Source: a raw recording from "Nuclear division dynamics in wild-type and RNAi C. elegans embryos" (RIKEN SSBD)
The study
A collection of 3D time-lapse recordings of early C. elegans embryos, either wild type (N2) or with one gene silenced by RNAi, made to measure nuclear division dynamics.

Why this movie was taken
It is one recording of many, one of three listed for RNAi of mel-32 (C05D11.11); wild-type recordings are also listed. It was not chosen for what it shows and may be uneventful. Imaging is label-free DIC: grey levels reflect optical relief, with no fluorescent marker. The six panels are six focal planes of the same embryo, 3.5 µm apart, in reading order (three above, three below), so a nucleus can pass from one panel to the next. Scale 0.158 µm per pixel. There are 162 frames, 40 s apart, from 0 to 107.3 min of recording; time since fertilisation is not recorded, and anterior is not marked. In this copy 131 frames are missing and black, leaving about 31 usable, so events can fall in gaps. Each frame was shrunk and divided by its median brightness, so overall brightness changes between frames cannot be interpreted.

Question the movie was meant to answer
When and where do nuclei divide in an early embryo after mel-32 RNAi, and how do these dynamics compare with wild type?

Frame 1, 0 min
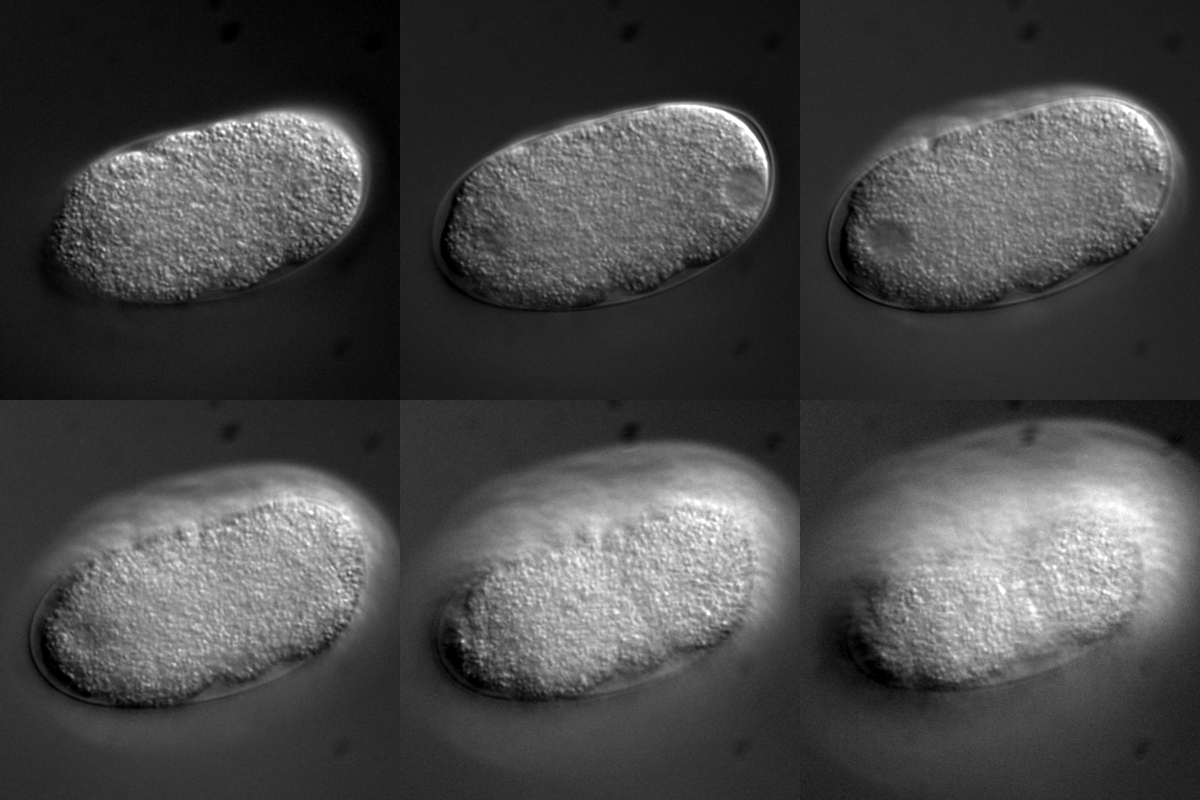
This is a C. elegans zygote inside its eggshell, a single cell packed with yolk granules. The nuclei exclude those granules, so they appear in DIC as smooth discs. In normal zygotes, the oocyte and sperm pronuclei form near opposite ends. Sperm centrosomes help polarise the actomyosin cortex and PAR proteins, and their microtubules bring the pronuclei together. An off-centre spindle then divides the cell into a larger anterior AB and a smaller posterior P1, and AB divides first.

mel-32 encodes serine hydroxymethyltransferase, which makes glycine and one-carbon units for thymidylate and purine synthesis. Its loss causes maternal-effect lethality. Depletion might therefore slow DNA replication and lengthen cell cycles, though maternal stores could mask this early on. The recording tests when and where nuclei divide.

The zygote is now in its first cell cycle, before pronuclear meeting: one smooth pronucleus lies against the cortex at one end and another sits near the opposite end, both visible in the third plane. Opposing indentations near mid-length, with a deeper cleft in the last two planes, are probably the pseudocleavage furrow, a transient cortical contraction, because the pronuclei are still apart. The furrow suggests that cortical contractility is working, but I cannot yet tell which end is anterior.

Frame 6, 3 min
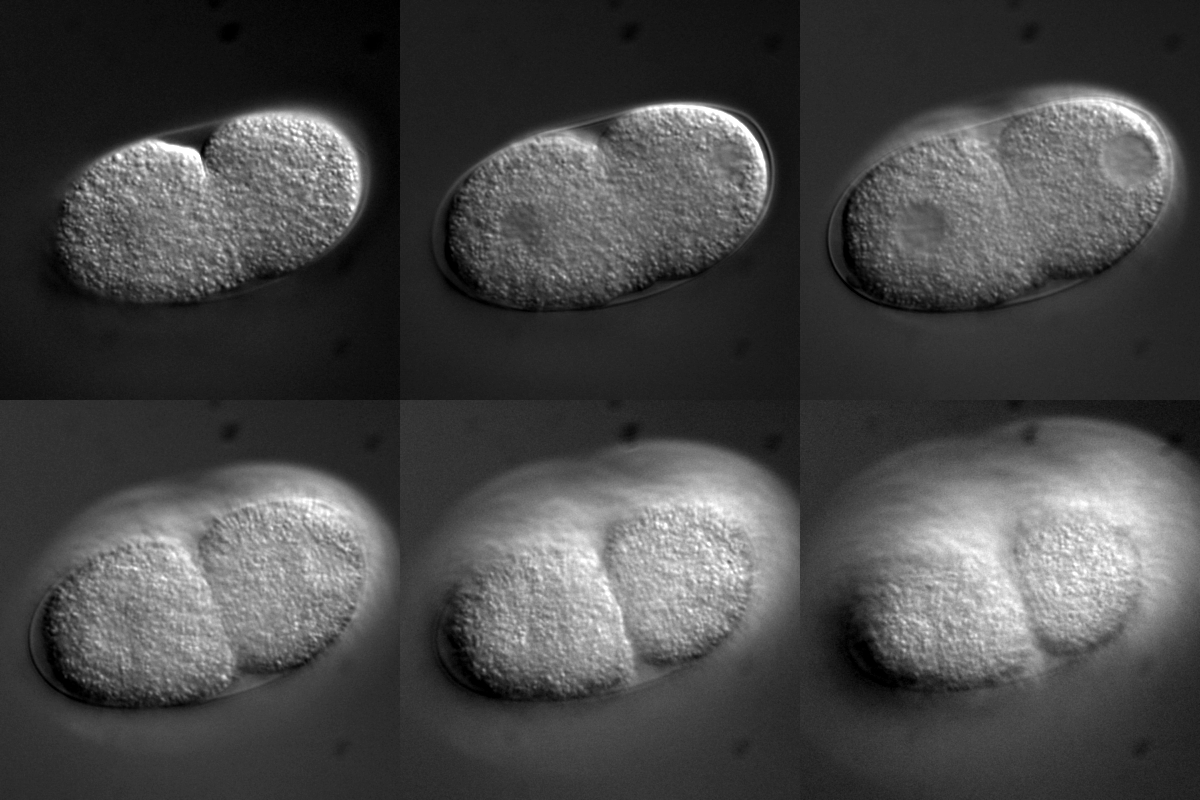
The zygote's cortex has contracted strongly around its middle, deepening the mid-length furrow in three minutes. The three deeper planes now show a cleft or boundary across the whole width, but the upper planes still show continuous cytoplasm beneath a one-sided notch, so I see no proof of complete separation. I still favour pseudocleavage, driven by anterior-directed actomyosin flow during polarisation. Two intact nuclei were already present when the furrow was shallow, and three minutes is too short for them to meet and complete mitosis. Late first cytokinesis with daughter nuclei reforming is the alternative; relaxation of the furrow would exclude it.

Both nuclei have swollen from about 5.5 µm to more than 7 µm across, consistent with pronuclear growth as chromatin decondenses. One has moved about 6 µm inward along the long axis, while the other has slid about 5 µm along the cortex without leaving it. The inward mover is probably the oocyte pronucleus starting its migration, which would make its slightly larger side anterior. Nothing here yet points to a mel-32 defect.

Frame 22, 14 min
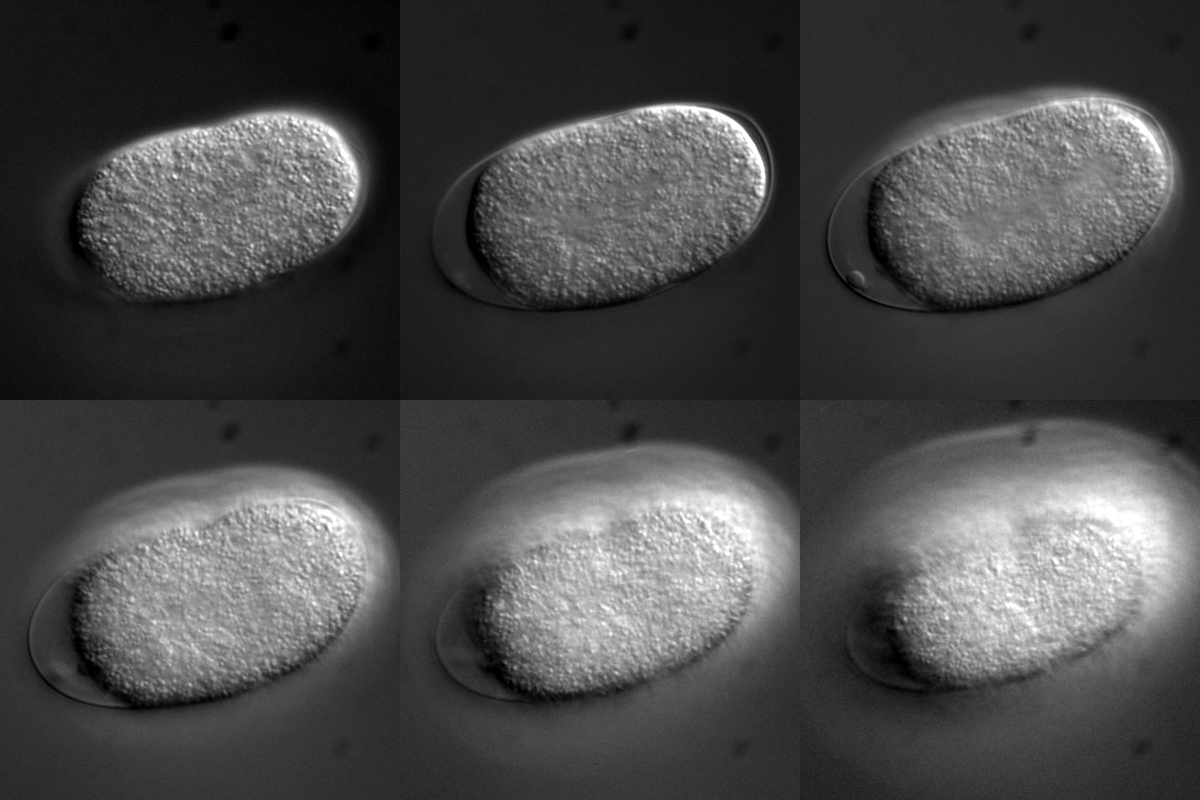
The zygote has relaxed its furrow and entered first mitosis. The cytoplasm is now continuous in every plane, which confirms pseudocleavage and rules out late cytokinesis. Both round pronuclei are gone; in the third plane, an elongated yolk-poor zone lies along the long axis near mid-cell, with granules radiating around its end nearer the gap. This is most likely the spindle, its microtubules excluding yolk and its asters aligning granules. The pronuclei presumably met and their envelopes broke down in the unseen interval. I cannot separate metaphase from early anaphase, and no cleavage furrow has started.

The cell has pulled away from the eggshell at one end, probably because fluid that occupied the furrow moved there as the cortex relaxed, with mitotic rounding contributing. A small round body in that gap is probably a polar body, supporting this end as anterior and the earlier inward mover as the oocyte pronucleus. Reaching mitosis within about 11 minutes suggests no gross first-cycle arrest after mel-32 RNAi.

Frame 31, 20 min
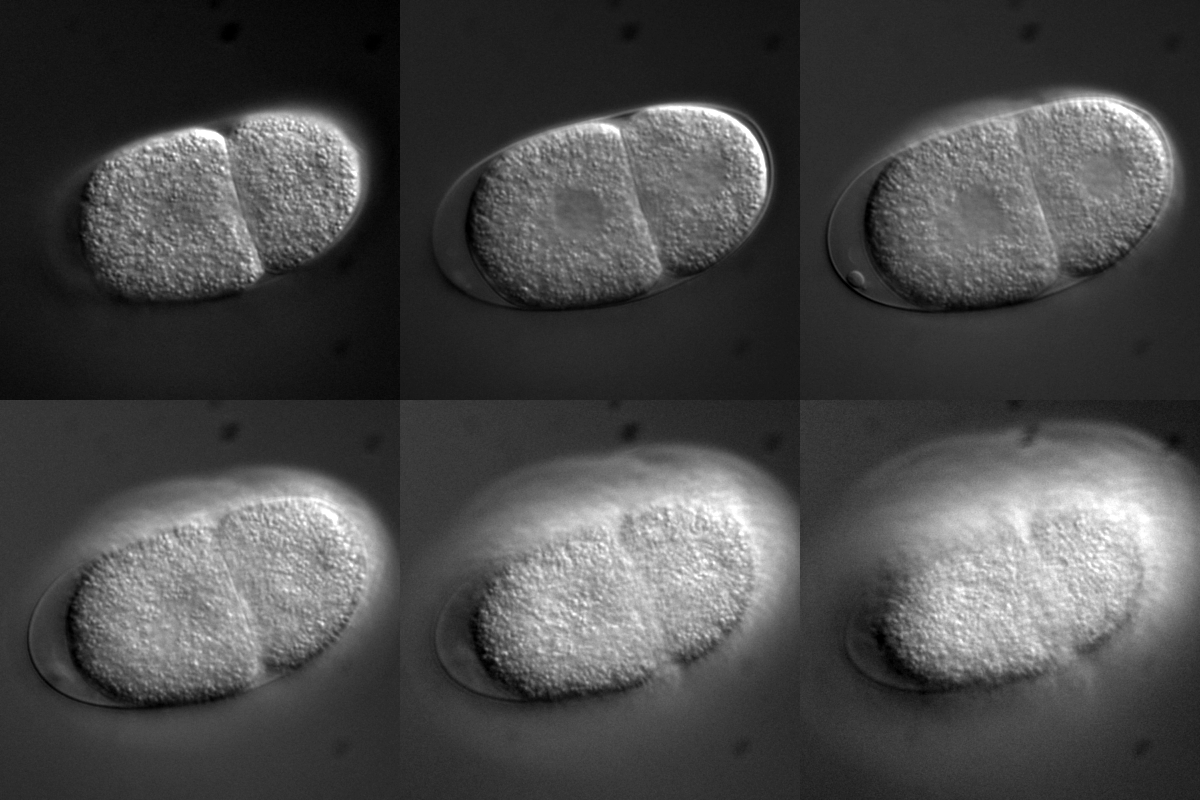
The zygote has completed its first mitosis and cytokinesis, producing two cells of unequal size. A boundary now spans the embryo in every plane, with re-formed, yolk-free nuclei on both sides, unlike the earlier furrow, which relaxed. The larger cell, on the polar-body side, is very probably AB and the smaller one P1, strengthening the earlier anterior assignment. The boundary lies roughly 57% of the cell length from the anterior end. This off-centre cut implies that PAR polarity and posterior-biased pulling on the spindle largely worked, although the spindle shift itself was not seen.

AB's nucleus is near its cell centre in the second and third planes; P1's looks smaller and clearest in the third. The smooth discs suggest both cells are in interphase or early prophase, with chromatin decondensed inside rebuilt envelopes. Going from spindle to two nucleated cells within six minutes argues against a gross mitotic-exit or cytokinesis defect. Any mel-32 effect on replication could still appear as delayed AB and P1 divisions.

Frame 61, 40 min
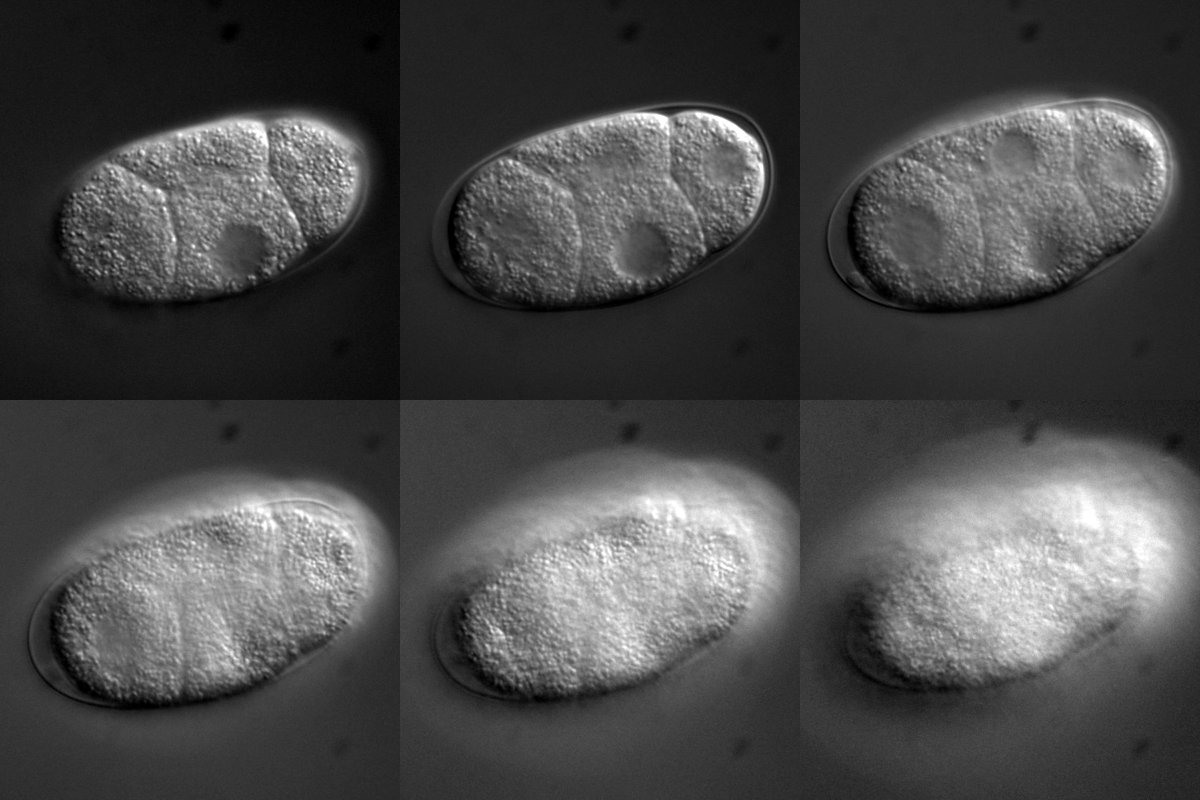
Both AB and P1 have divided, giving a four-cell embryo with a yolk-free nucleus in each cell. The divisions came late in the interval: at 25 min the embryo still had two cells, each with one intact nucleus. P1's nucleus had swollen from about 7 to 8 µm while AB's was about 9 µm, and AB had rounded up and bulged into P1, as cells approaching mitosis do.

Now one cell fills the anterior end (ABa), the smallest occupies the posterior (P2), and two lie side by side between them, presumably ABp and EMS. Their mutual boundary is faint, probably because it is oblique to the focal planes. I cannot yet tell which is which, as both reach ABa and P2, so dorsal and ventral remain unassigned. In normal embryos, contact with P2 delivers Notch signals to ABp and Wnt signals to EMS.

The nuclei are round and intact across the upper four planes, so no cell is visibly in mitosis. P2's small size suggests that P1 also divided unequally, with polarity retained. ABa has moved into much of the anterior gap, probably as dividing cells repacked inside the shell.

Two divisions within 15 minutes argue against a severe mel-32 delay, but the gap from 25 to 40 min hides the AB–P1 order and lag.

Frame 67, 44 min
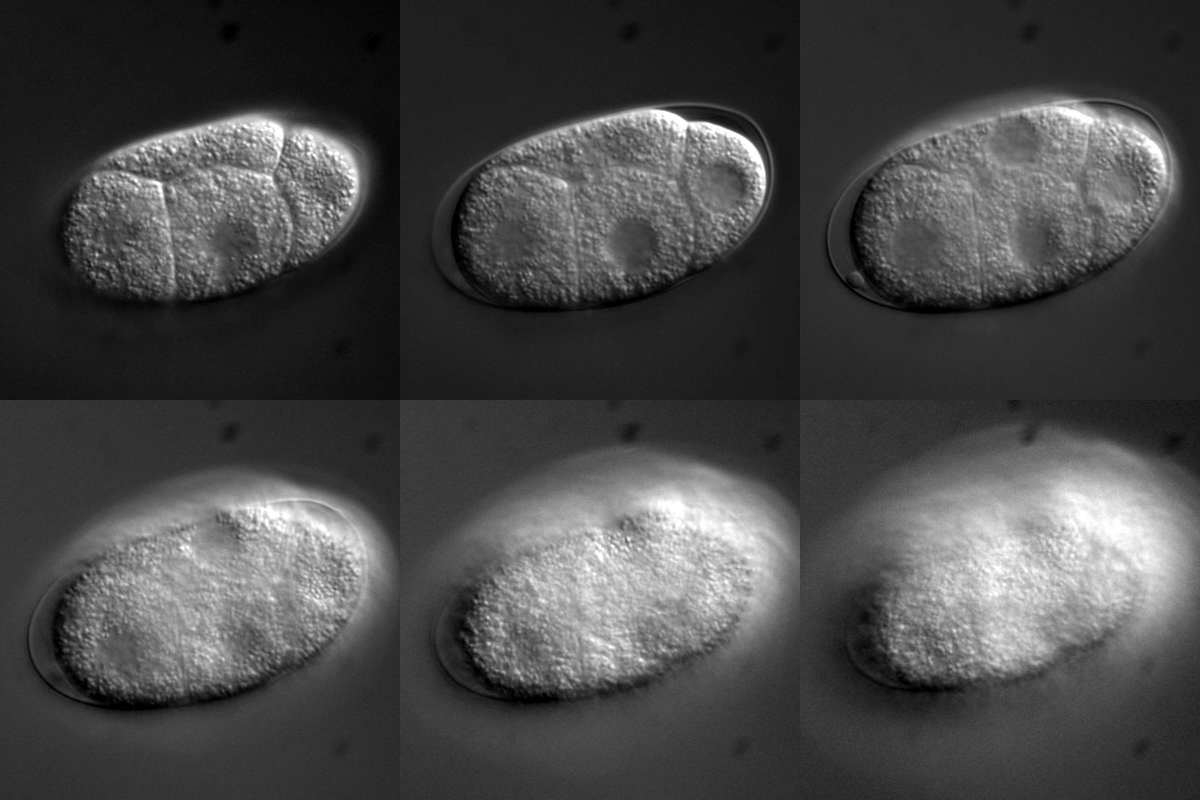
The four cells are repacking inside the eggshell while remaining between divisions. Most of the change falls after 41 min. The upper middle cell now extends farther over ABa and also toward P2, its junction with P2 shifting about 2 µm posteriorly. P2 and its nucleus shift a few micrometres toward the lower middle cell, opening a gap under the shell on P2's other side. The boundary between the middle cells, faint before, is now clear in the upper planes, and ABa meets the lower cell along a straighter border.

Cortical tension and adhesion, acting within the shell's confinement, probably drive this rearrangement after cytokinesis. The lower cell's nucleus has moved slightly off the outer cortex toward its cell centre, probably through microtubule-based centring.

The upper cell's spreading weakly favours ABp, with EMS below, but both still touch P2. All four nuclei remain round, so no next mitosis is evident; the first pair to divide should test these identities.

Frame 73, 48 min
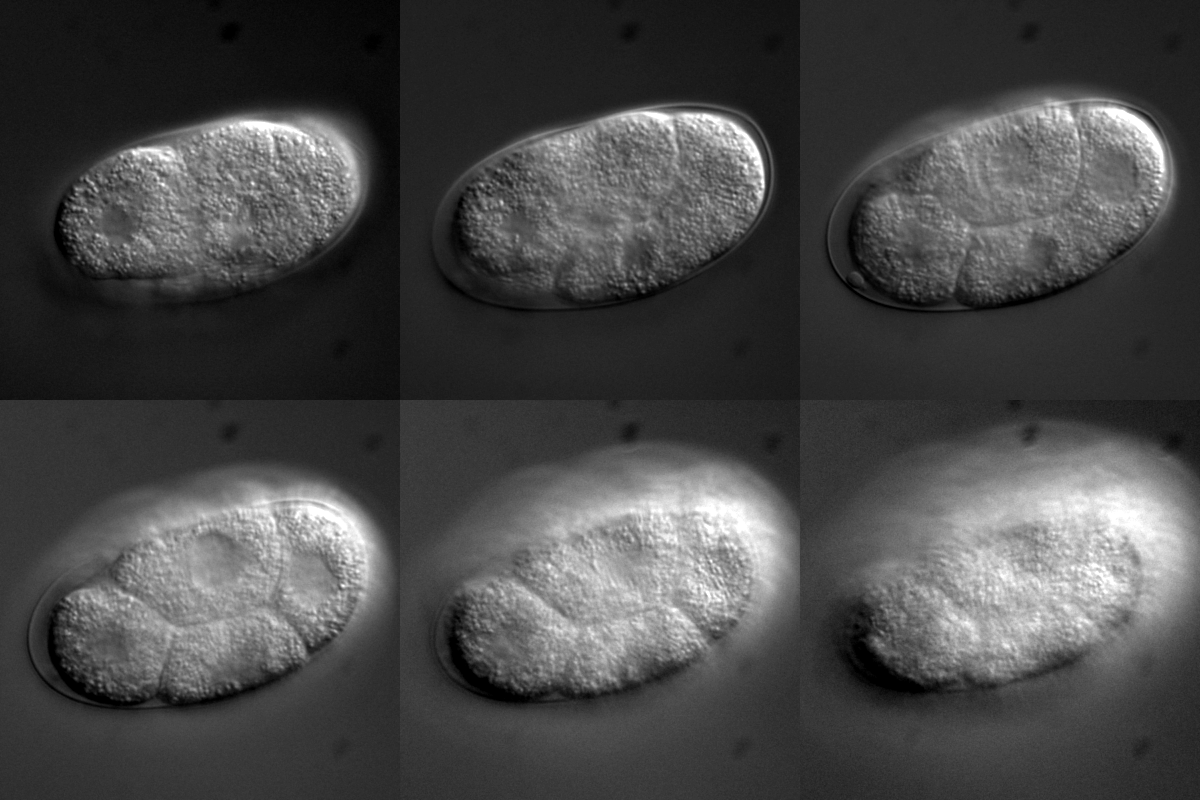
ABa has divided, and the lower middle cell very probably has too, so the embryo is now at about six cells. ABa's single nucleus has been replaced by two smaller ones at different depths, one in the first plane and one in the third and fourth. The lower middle cell likewise has a small yolk-free spot in the first plane and a separate, bounded cell deeper down, though the membrane between its daughters is unclear. Both cells therefore divided largely through the depth of the embryo, as expected for the left–right AB divisions.

The upper middle cell remains undivided, rounded around one large nucleus that probably marks late interphase or prophase; P2 also keeps one nucleus. This order corrects my earlier lean: the lower cell is probably ABp (dorsal) and the upper one EMS (ventral).

ABa and ABp cycling ahead of EMS and P2 matches wild-type asynchrony. Going from intact nuclei to daughter nuclei within about four minutes suggests that mel-32 RNAi has not noticeably slowed mitosis.

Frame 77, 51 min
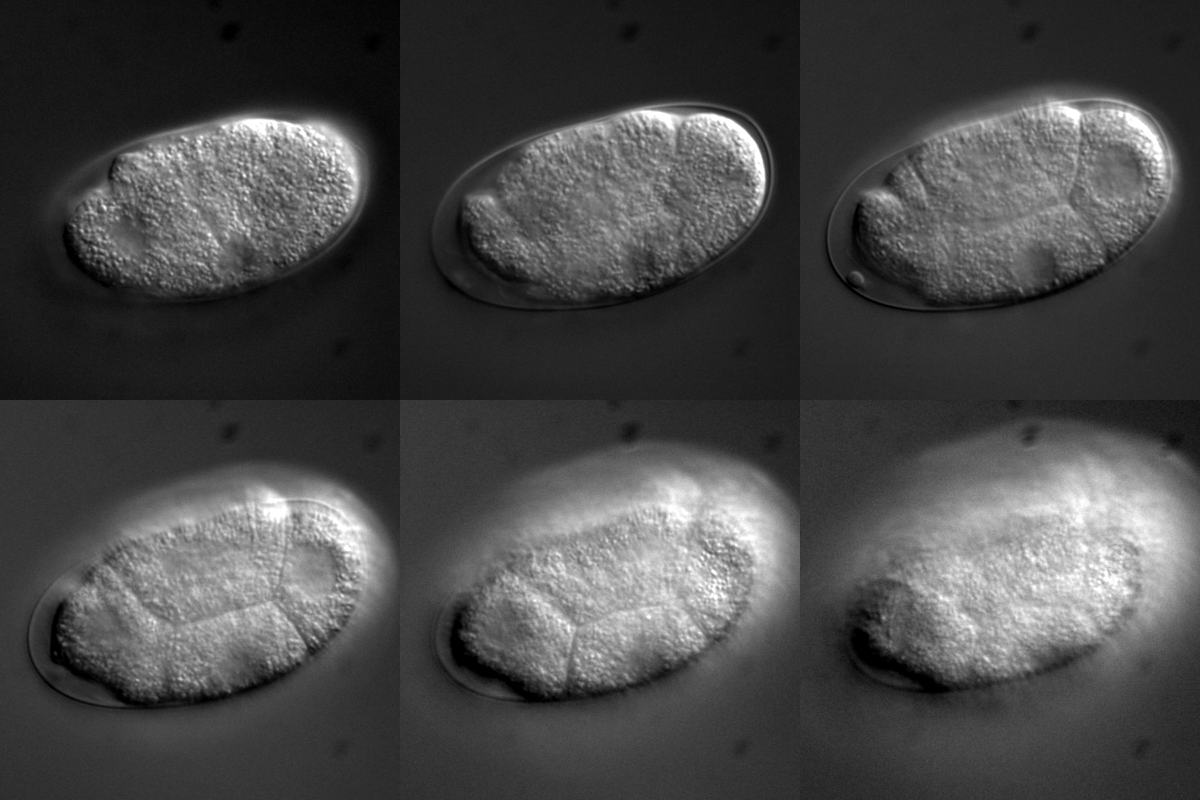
EMS has entered mitosis while P2 still waits. EMS's large round nucleus, blurred by 49 min, is gone by 50 min. At 51 min the middle planes instead show a smooth, yolk-poor zone stretched along the long axis, most likely the spindle. The cell lengthens with it, and no cleavage furrow is visible. In normal embryos, Wnt and Src signals from P2 turn this spindle onto the anterior–posterior axis. This orientation suggests that the signalling works and strengthens the EMS identity.

P2 keeps an intact nucleus, so the order AB daughters, EMS, then P2 still matches wild type and shows no obvious mel-32 effect.

The AB daughters are settling into separate cells, with a clear boundary now between the ABa and ABp daughters in the first plane. The two ABa daughters are turning about each other: the shallow nucleus shifts about 2 µm dorsally, while its deeper sister shifts about 4 µm ventrally. Their separation along the anterior–posterior axis changes by only about 1 µm. In other work, chiral cortical flows skew the ABa and ABp divisions in this transverse plane as well as along the axis (PMC7394549). That could explain the turn, but settling inside the shell could contribute.

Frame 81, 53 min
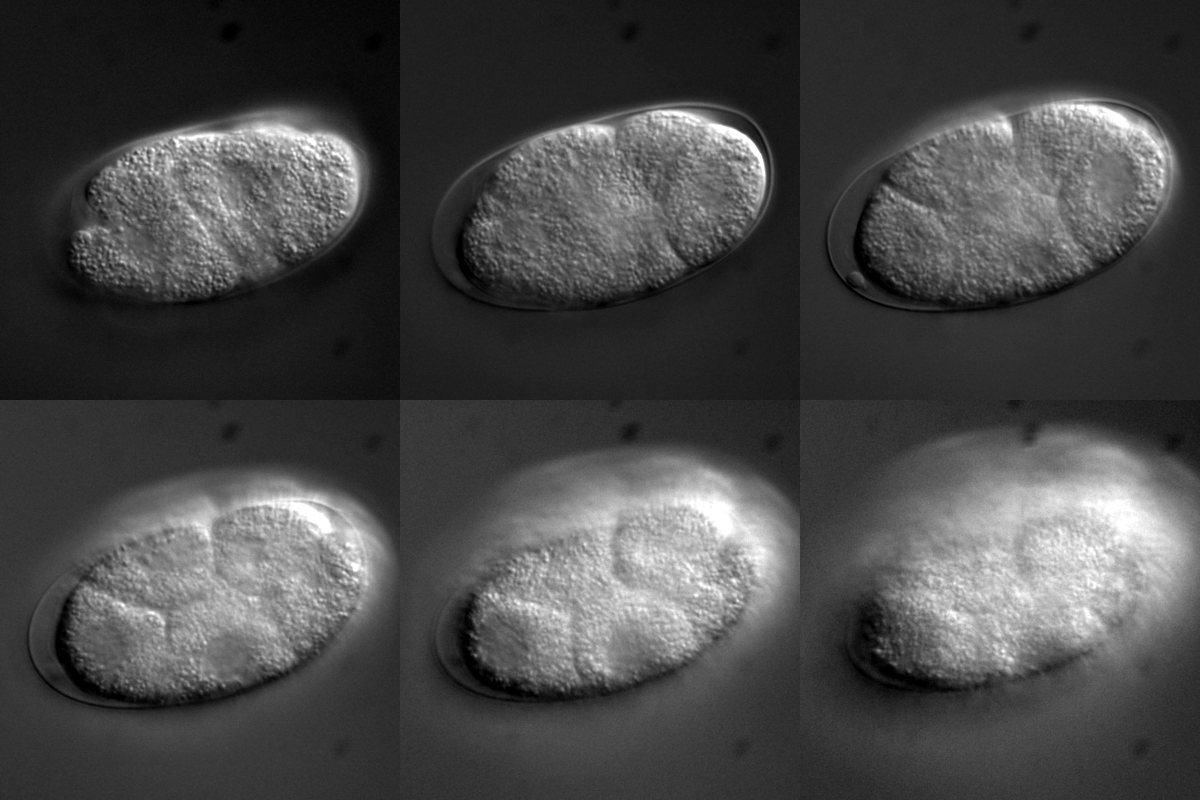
EMS has completed anaphase and is dividing into an anterior MS and a posterior E, bringing the embryo to about seven cells. A furrow absent at the start of the interval cuts inward from the ventral surface near EMS's mid-length within a minute and is deep by 53 min, when the fifth plane shows a rounded posterior daughter. The furrow cuts across the long axis where the spindle lay, confirming the anterior–posterior division. In normal embryos, Wnt signalling from P2 also makes the posterior daughter the gut founder, but DIC cannot show that fate.

E spreads several micrometres posteriorly as the furrow forms, shifting its outer junction with P2 toward the pole. Spindle elongation and rounding of the daughter inside the shell probably drive this. The anterior cells also fill more of the space under the shell.

P2 has not visibly divided. Its yolk-free zone is broader and softer-edged, perhaps late prophase or just a change in depth. P2 still lags EMS, consistent with wild-type order.

